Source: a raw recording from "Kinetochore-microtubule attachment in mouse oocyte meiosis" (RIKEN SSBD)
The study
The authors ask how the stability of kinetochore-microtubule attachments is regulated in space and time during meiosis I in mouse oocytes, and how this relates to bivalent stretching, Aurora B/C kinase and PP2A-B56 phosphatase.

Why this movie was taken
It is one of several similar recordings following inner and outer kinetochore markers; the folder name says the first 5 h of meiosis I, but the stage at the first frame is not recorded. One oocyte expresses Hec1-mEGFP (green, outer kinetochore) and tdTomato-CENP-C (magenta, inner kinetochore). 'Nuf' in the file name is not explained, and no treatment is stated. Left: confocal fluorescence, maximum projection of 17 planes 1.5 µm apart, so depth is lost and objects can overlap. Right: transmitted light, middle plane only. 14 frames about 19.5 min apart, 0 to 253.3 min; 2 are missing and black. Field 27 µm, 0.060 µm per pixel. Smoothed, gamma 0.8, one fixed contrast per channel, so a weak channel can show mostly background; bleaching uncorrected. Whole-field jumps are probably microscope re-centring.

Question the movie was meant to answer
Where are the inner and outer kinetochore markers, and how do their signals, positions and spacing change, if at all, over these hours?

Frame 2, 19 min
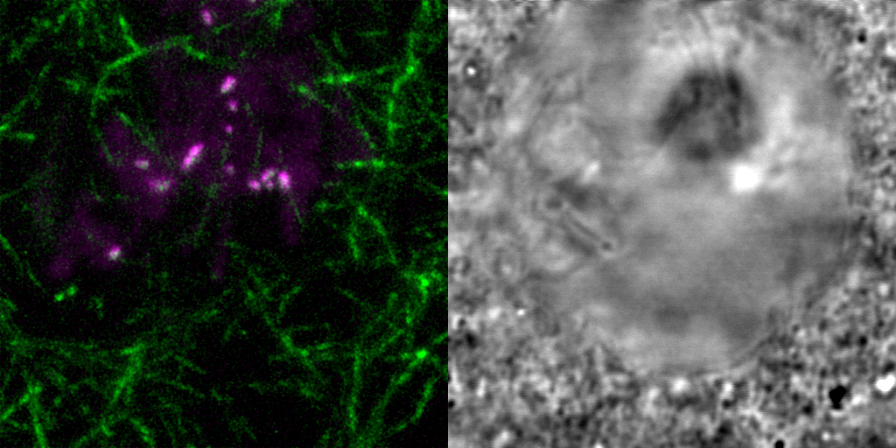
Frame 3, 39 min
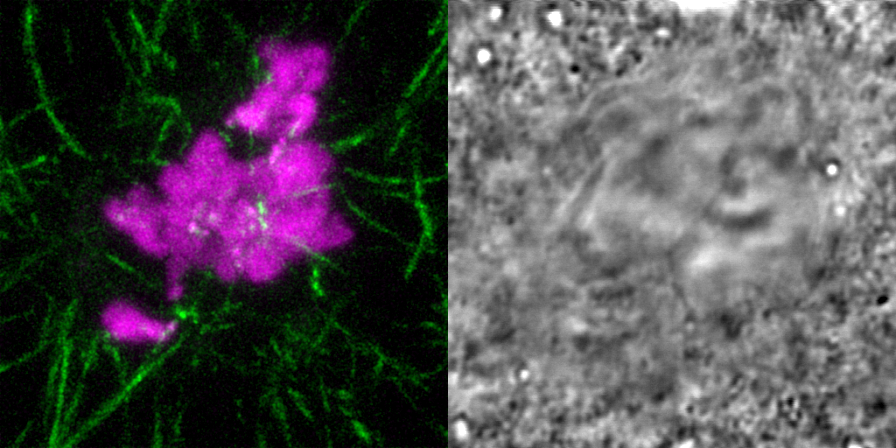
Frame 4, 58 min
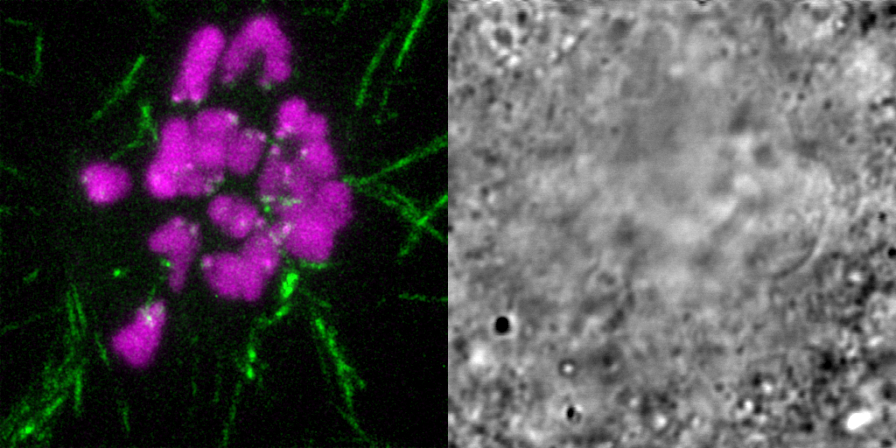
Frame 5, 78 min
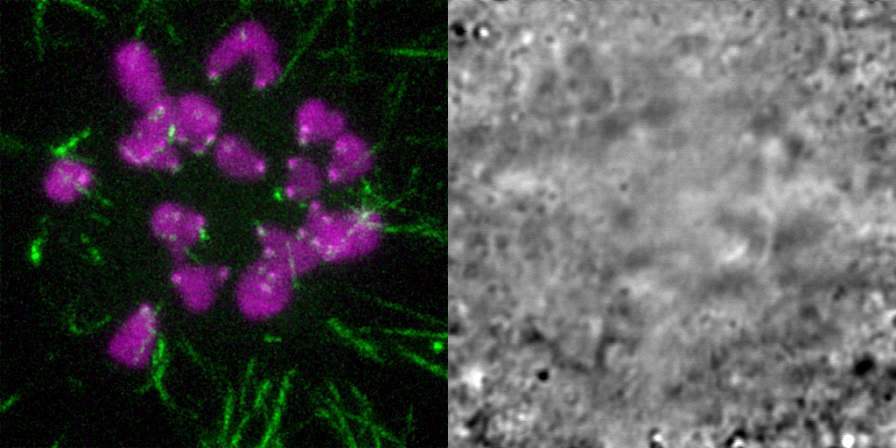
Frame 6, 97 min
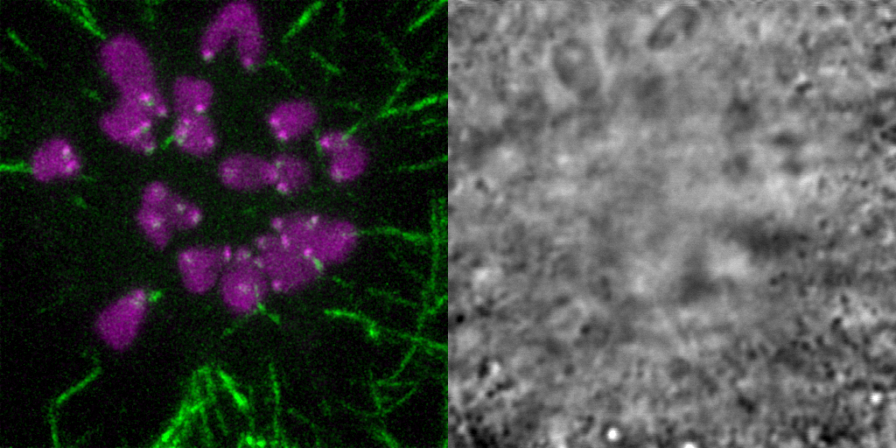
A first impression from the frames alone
CENP-C floods the arms within one interval after nuclear breakdown, then leaves them selectively. Seen: arm CENP-C is only a faint haze at 19 min, dominates the chromosomes at 39 min, then falls steadily while the centromeric foci keep their contrast. Established: CENP-C can bind nucleosomes and DNA, and it normally concentrates at centromeres. Inference: the nuclear haze at 0 min looks too weak to supply the coating by condensation alone. The protein may be captured from a large, dilute cytoplasmic pool or newly made, and later released as kinase activity, chromatin state or supply changes. Overexpression may create the effect, but its timing could still report a change in chromatin affinity during prometaphase.

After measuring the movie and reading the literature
Tagged CENP-C coats chromosome arms, then leaves
In two mouse oocytes filmed through nuclear breakdown, a fluorescent version of the centromere protein CENP-C covered whole chromosomes by the 39-minute frame, and then drained off the arms over hours while the centromere spots stayed about as bright; added protein may be the cause.

What cannot be tested comes first. There is no tag-only control, dose series, endogenous tag or raw stack, and the source paper could not be read. The cause is therefore open. The phenomenon is not.

Before nuclear breakdown, tagged CENP-C forms bright centromere clusters in a dim, nearly even nuclear haze. In both oocytes whose breakdown was filmed (2 of 2), the chromosomes are coated by 39 min: main rises from 0.093 to 0.602 between 19 and 39 min, and L13 is coated by 19 min. Arms then fade in all four early oocytes, with half-times of 54-63 min in three and 159 min in L18, whose chromosomes stay clumped.

Could projection create this? Overlap may inflate the 39 min clump, and the rise itself rests on pooled chromatin. The decline does not: single isolated bivalents in main go from 0.703 (n=1) and 0.622 (n=4) to 0.102 (n=7).

Are centromeres spared? In main, spots rise slightly (0.355 to 0.407) from 97 to 253 min while arms fall threefold; in L13 they hold at 0.375-0.384 while arms fall by a third. Equally selected dark spots give only 0.03-0.08, so these are real. But L9 spots fall 51% against 76% for arms, L18 spots are too weak, and at 39-58 min noise on the bright arms corrupts the measure. Selectivity is thus clear in 2 of 4, partial in one and untested in one.

Bleaching has another signature: in the 5 h movie arms and spots lose the same 52-53%, although its laser settings may differ. A laser step is unlikely, since L9 arms fall while L18 rises, and L13 brightens before main. Yet all three rising movies peak at the same 39 min frame, which a shared cause would also give.

One inference of the first reader fails. Spread through a nucleus of some 4,700 cubic micrometres, the haze amounts to about 206-241 units, comparable to the arm coat's 130-264 (order of magnitude only). New protein is not required. Condensation alone fits poorly, since at 19 min the haze is gone while arms hold about a fifth of their later signal. I infer that chromatin or CENP-C changes state near breakdown and the arms gather the dispersed pool (0.5).

The nearest paper opened reports CENP-C becoming immobile at centromeres in chicken mitosis and cites CDK1 phosphorylation; arm coating and its loss over hours remain as new. Exogenous CENP-C in mouse oocytes is described as kinetochore-localised. Why arms empty, falling affinity or falling free protein, cannot be decided. Excess protein filling weak sites is the likeliest deflation (0.75), so interest is moderate.

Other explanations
1. Laser or contrast change at 19-39 min: against it, L9 falls while L18 rises, L13 is bright at 19 min when main is faint, and foci do not brighten 6x. For it, three rising movies peak at 39 min and shared settings are unproven (0.03).
2. Photobleaching as main cause of decline: against it, foci hold in main and L13 while arms fall, and the 5 h movie shows equal loss. For it, L9 foci fall 51%, so bleaching or focus may contribute there; foci replenishment could mask it (0.1).
3. Projection, overlap, stretching, focus: isolated single bivalents show the same decline and area is nearly constant. They can affect the 39 min clump and chromosome-to-chromosome brightness (0.04).
4. Condensation alone concentrating bound protein: main chromatin at 19 min holds about 5-6x less than at 39 min over similar area (83 versus 109 um2), which does not fit; pre-breakdown enrichment is slight. Not excluded (0.2).
5. New synthesis or fluorophore maturation: rise looks too fast, but not measured (0.08).
6. Decline from falling free protein versus falling affinity: not separable, about equal.
7. Excess protein or the tag fills weak sites: excess 0.75; tag untestable.

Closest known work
Nearest: PMC8942963 (opened, passages). DT40 FRAP: CENP-C mobile in interphase, immobile in mitosis through its CENP-A-binding domain; cites Watanabe 2019 and Ariyoshi 2021 (not opened) for CDK1 promoting CENP-A nucleosome binding. Same: a cell-cycle rise in CENP-C binding and a stable centromeric pool. Differs: centromeres, mitosis, endogenous loci. Left as new: an arm coat after oocyte nuclear breakdown and its loss over hours.
PMC13679647 (opened, passages): mNeonGreen-CENP-C from mRNA in mouse oocytes localises to kinetochores, without alignment defects by itself. Same cell and approach; no arm kinetics in the passages read, figures and videos not seen.
PMC10721191 (opened, passages): Drosophila oocytes; overexpressed CID spreads on chromatin and recruits CENP-C there. Differs: needs ectopic CENP-A, no time course.
PMC8486315 (opened): no relevant text.

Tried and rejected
Otsu masks in dense-z movies locked on to foci; replaced. The arm value of main frame 1 in a check is halo round foci; not used. Early focus/arm ratios (39-97 min) withdrawn: a check's dark-spot null shows strong noise selection on bright arms until about 78 min. Absolute comparison between movies not used (each has its own contrast). Predicting bleaching in the early series from the 5 h movie not done (laser settings unknown). L18 selectivity dropped. MII mask too small for a firm number. Two last searches refused, quota spent, so the literature check is incomplete.

